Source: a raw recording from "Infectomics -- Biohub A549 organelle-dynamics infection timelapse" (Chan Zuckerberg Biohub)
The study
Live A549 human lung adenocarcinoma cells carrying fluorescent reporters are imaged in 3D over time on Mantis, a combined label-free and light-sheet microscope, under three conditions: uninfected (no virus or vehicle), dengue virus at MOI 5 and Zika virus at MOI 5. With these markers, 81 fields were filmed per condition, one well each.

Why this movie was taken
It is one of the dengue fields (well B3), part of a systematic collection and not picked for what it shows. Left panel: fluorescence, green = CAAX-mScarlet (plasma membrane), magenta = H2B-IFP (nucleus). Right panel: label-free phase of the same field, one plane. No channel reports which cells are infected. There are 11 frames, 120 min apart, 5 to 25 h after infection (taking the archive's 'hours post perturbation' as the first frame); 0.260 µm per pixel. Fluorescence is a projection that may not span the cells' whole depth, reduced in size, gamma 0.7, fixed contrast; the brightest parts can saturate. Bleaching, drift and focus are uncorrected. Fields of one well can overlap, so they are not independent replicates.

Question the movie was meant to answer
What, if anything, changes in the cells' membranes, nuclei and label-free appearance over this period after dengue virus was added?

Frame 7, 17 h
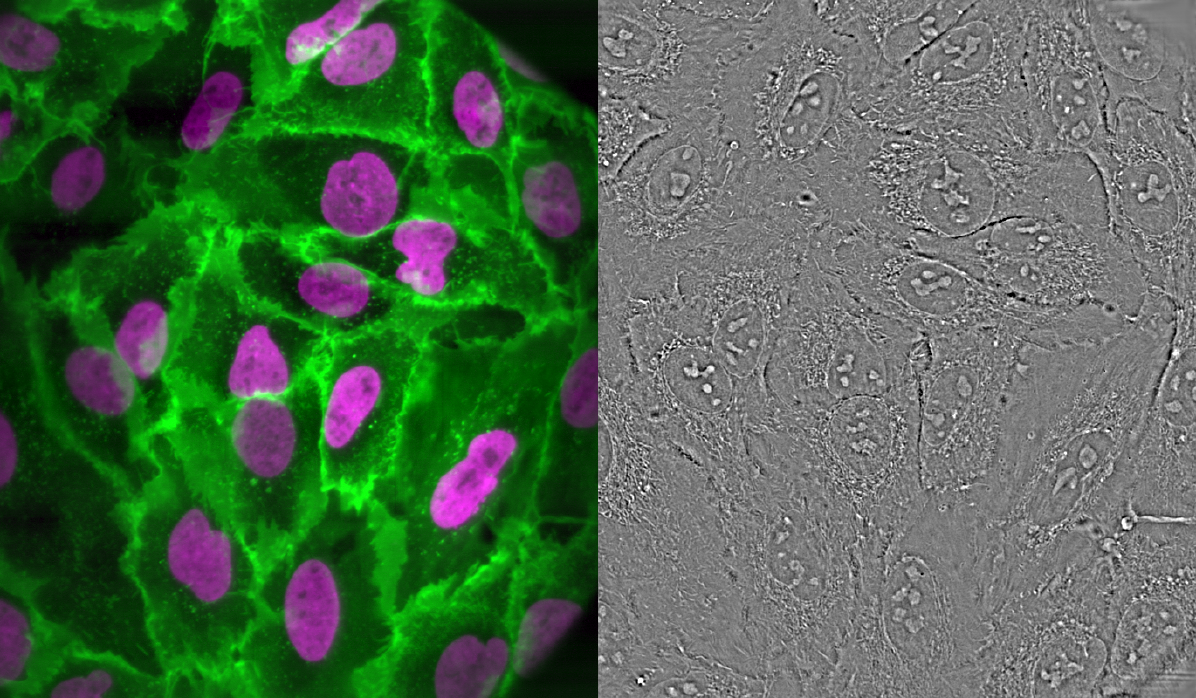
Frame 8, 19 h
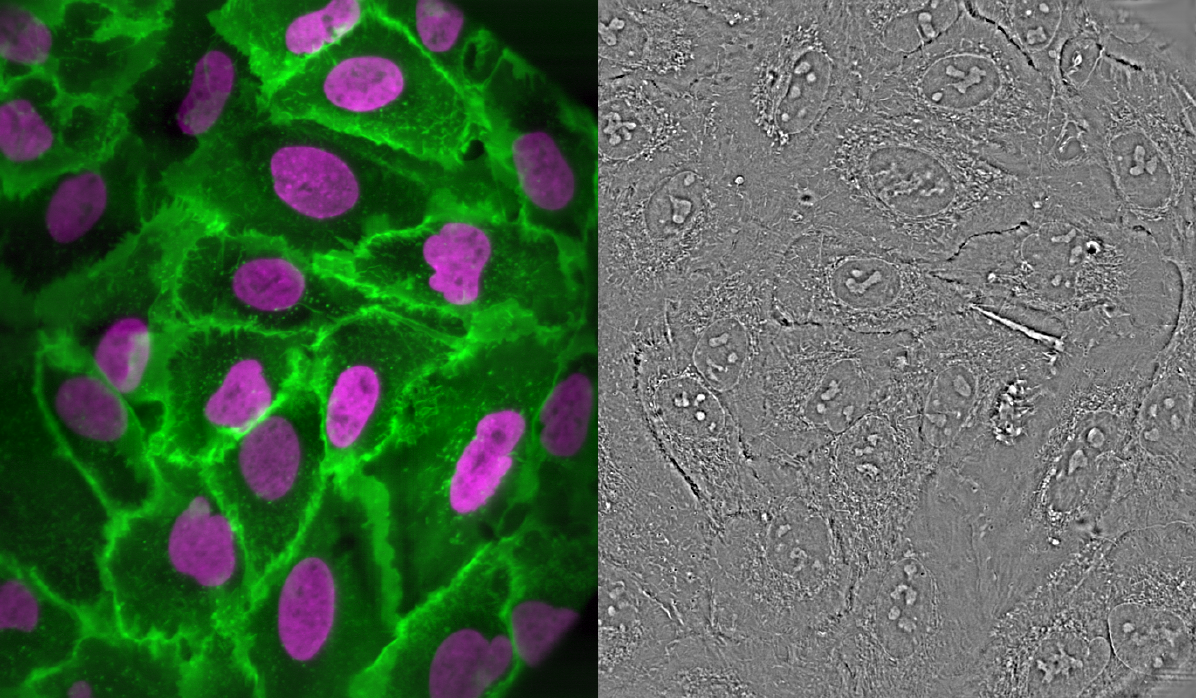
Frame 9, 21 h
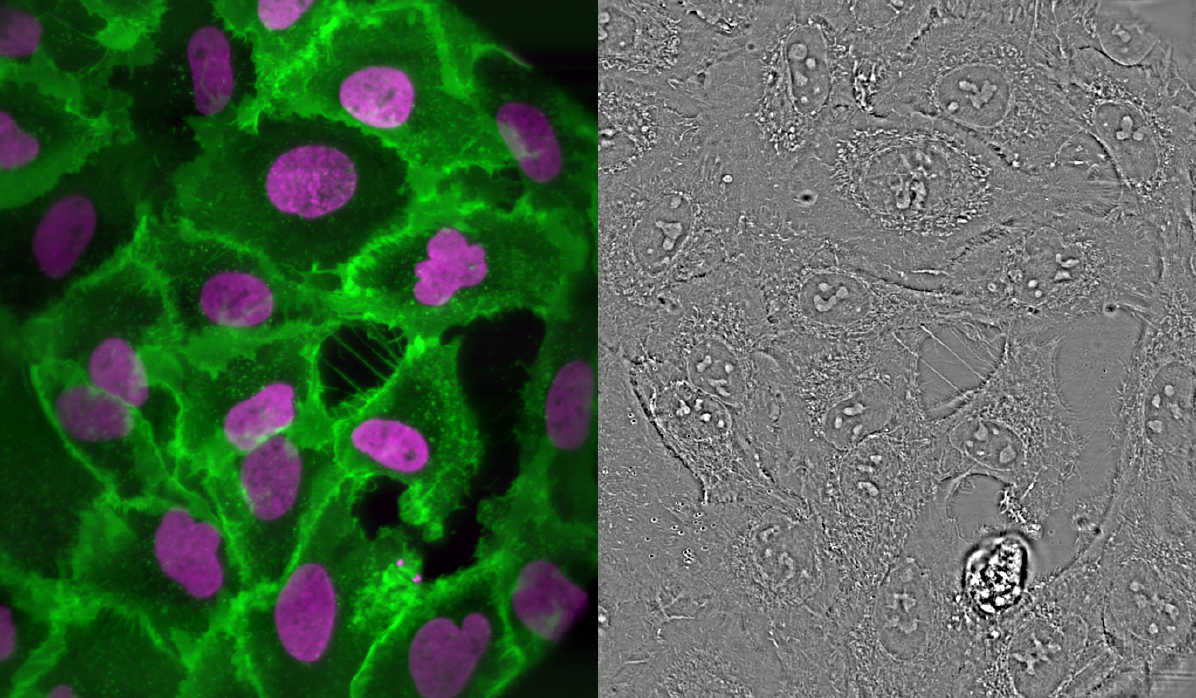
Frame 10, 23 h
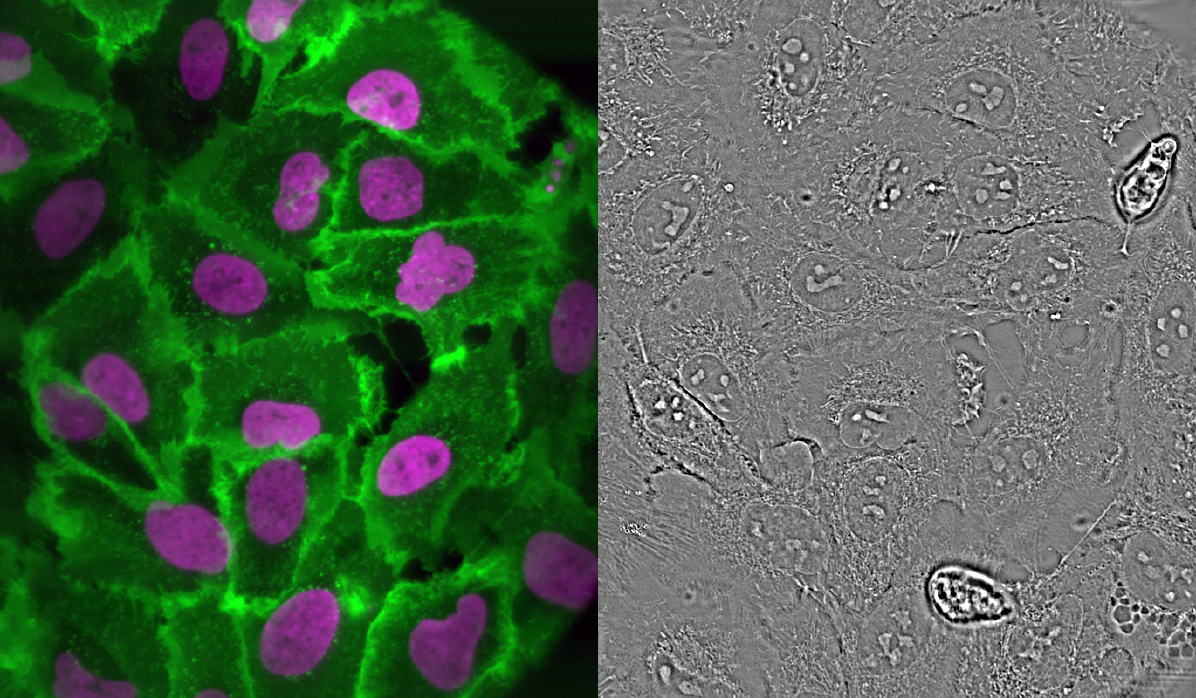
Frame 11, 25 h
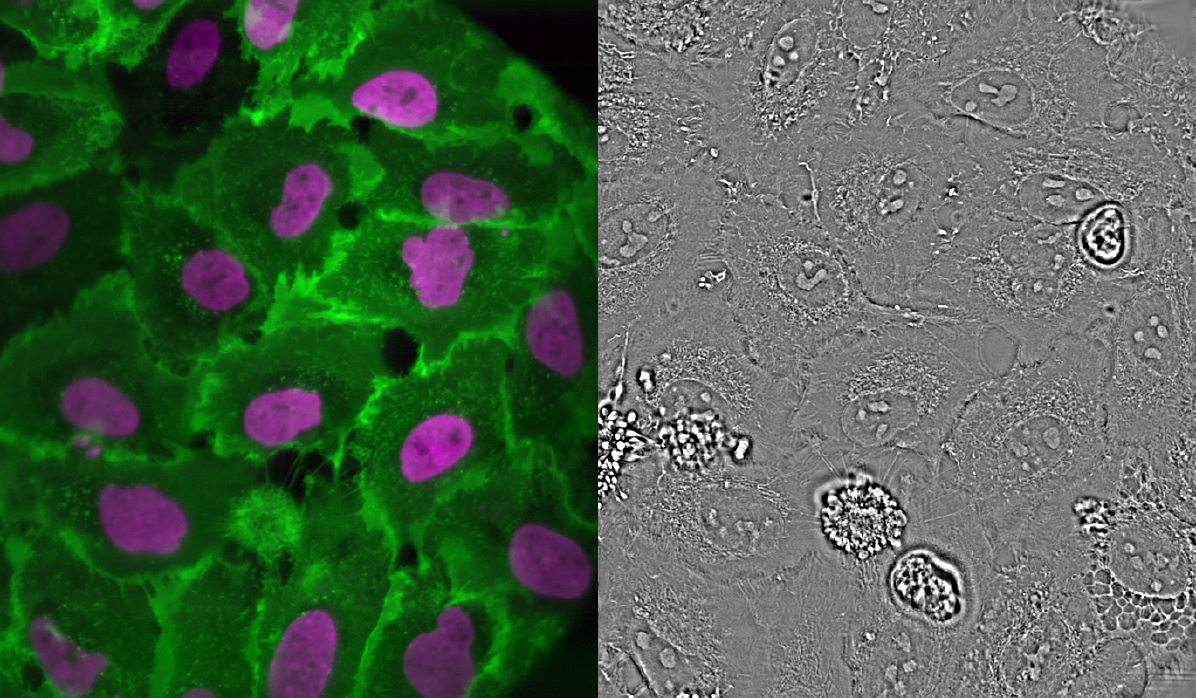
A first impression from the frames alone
Foam of round vacuoles around an intact nucleus. Vesicles beside the nucleus at 23 h become a foam around it by 25 h while nucleoli stay visible, unlike the shrunken corpses elsewhere. The cell is vacuolating without yet losing its nucleus, which suggests a different route of injury or stress. The summary reports a similar lattice in another dengue field and none in three uninfected fields. Swollen endosomes, lysosomes, macropinosomes or ER are all possible.

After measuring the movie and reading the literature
Foam of vacuoles around an intact nucleus
Two cells, one in each of two of three dengue-treated fields examined, filled with a honeycomb of watery-looking compartments between 21 and 25 hours while keeping their nuclei; neither of two uninfected fields showed a full honeycomb, but one had a milder cluster, so a link to the virus is not established.

What is untested comes first: no channel shows infection, no marker names the organelle, and the movie ends before the cell's fate. A viral cause and a separate route of injury are therefore not shown.

What is seen is solid for one cell. At the lower-right edge, a flat cell without vacuoles at 19 and 21 h has a patch of phase-dark, bright-walled compartments beside its nucleus at 23 h, and a packed polygonal foam at 25 h. The largest measure about 4 um. Nucleoli remain, and the H2B nucleus stays smooth without condensing, unlike the refractile corpses nearby. Dark contents, where nucleoli are bright, suggest fluid rather than lipid (inference). The counts do not show growth after 23 h (30 then 22 compartments; 129 then 117 um2), so the final spread is an eye judgement.

One other cell, in dengue field 003001, forms the same lattice between 21 and 25 h. Its nucleus persists, though H2B develops an uneven pale gap. Dengue field 006004 shows none. That is 2 cells in 2 of 3 dengue fields, or 1 of 2 leaving out the field chosen for it. The single Zika field has coarser vacuoles around 3-4 nuclei; one such cell shows few by 25 h, through recovery or a change of plane.

The control is not clean. Neither of two uninfected fields has the full lattice, but one cell in 004004 gains about 15 separate dark vacuoles over the same hours. A Zika-field cell has a few at 5 h. On these field counts the lattice does not distinguish dengue from uninfected (one-sided Fisher p = 0.3, by hand), and any vacuole cluster even less (p = 0.6). The automatic counter failed its positive control and scored uninfected fields up to 9.

Single-plane phase reconstruction can exaggerate walls and darkness, but would not make a lattice in one cell among sharp neighbours; the fluorescence projection is a separate image and shows no vacuole walls, which is weak evidence.

Vacuolation is real; virus-associated stress (about 50%) and infection-independent stress or endosomal swelling (about 40%) remain close rivals. The record reports nothing on this. The nearest paper opened, PMC9555206, reports vacuoles in 217 of 247 Zika-infected neural progenitors; PMC7508361 reports them in Zika myoblasts. What is left as new is modest: watching the foam form, label-free, in two dengue-treated A549 cells. Blind scoring with viral antigen, ER, LAMP1 and fluid-phase markers would decide.

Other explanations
(1) Infection-independent stress (late culture, light) or ordinary macropinosome/lysosome swelling in A549: about 40%. For: the uninfected cell in 004004 gains its cluster at 21-25 h, the same hours; a few dark vacuoles also occur in a Zika-field cell at 5 h, too early to be late infection. Against: the uninfected cluster is about 15 separate spheres on one side of the nucleus, not a packed lattice. (2) Response to contact with a dying neighbour: about 5%. For: a refractile clump touches the main cell at 25 h. Against: the foam is already there at 23 h. (3) Lipid droplets: under 5%; these are dark where nucleoli are bright. (4) Gaps seen through or between cells: under 5% here; CAAX shows no holes. Some large Zika spaces at 25 h may be retraction gaps. (5) Processing artefact: under 3%. The phase is a single reconstructed plane at fixed contrast, so halos can brighten walls and clipping can exaggerate darkness, but that would not create a lattice in one cell with sharp neighbours. The CAAX and H2B projection is a separate image and did not produce the phase lattice.

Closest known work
Nearest opened: PMC9555206 (matched passages): 217 of 247 Zika-infected neural progenitors vacuole-positive; it also summarises ER-derived vacuolation and paraptosis-like death in Zika-infected HeLa, fibroblasts and astrocytes. Same: flavivirus, massive cytoplasmic vacuoles. Differs: Zika, neural progenitors, electron microscopy, infected cells identified. PMC7508361 (matched passages): Zika myoblasts, caspase-independent vacuolation at 48 h; differs in virus, cell and time. PMC5470047 (Monel et al. 2017): could not be opened, known only through those two. PMC8121593 (opening of abstract only): dengue exposure vacuolates blood monocytic phagocytes. PMC9640912 (searched for vacuol-, A549, dilat-, no match; abstract): live ER expansion in dengue infection. PMC9267113 (abstract only): drug-induced methuosis in A549, so these cells can vacuolate without virus. Left as new: only a label-free two-hour-step view of the lattice forming in 2 dengue-treated A549 cells of unknown infection status.

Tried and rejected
Whole-field counter: hits the foam in the main movie and 003001 at 25 h, but reports only 5 in 003001 at 23 h, where vacuoles are visible by eye, misses the large Zika vacuoles, and gives up to 9 in uninfected fields; so it fails its positive control and is not used for absence or frequency. Absence was judged by unblinded eye on whole-field sheets. CAAX-positive vacuole walls: none seen, but the projection may miss that depth. Compartment growth from 23 to 25 h: not supported by the numbers. Nuclear swelling: edge-cropped, rejected. In 003001 the nucleus is not as clean as in the main cell: its H2B shows a pale, uneven gap at 23-25 h, so 'intact' there means present, not normal. Third uninfected field and two dengue fields not opened (five-movie limit).

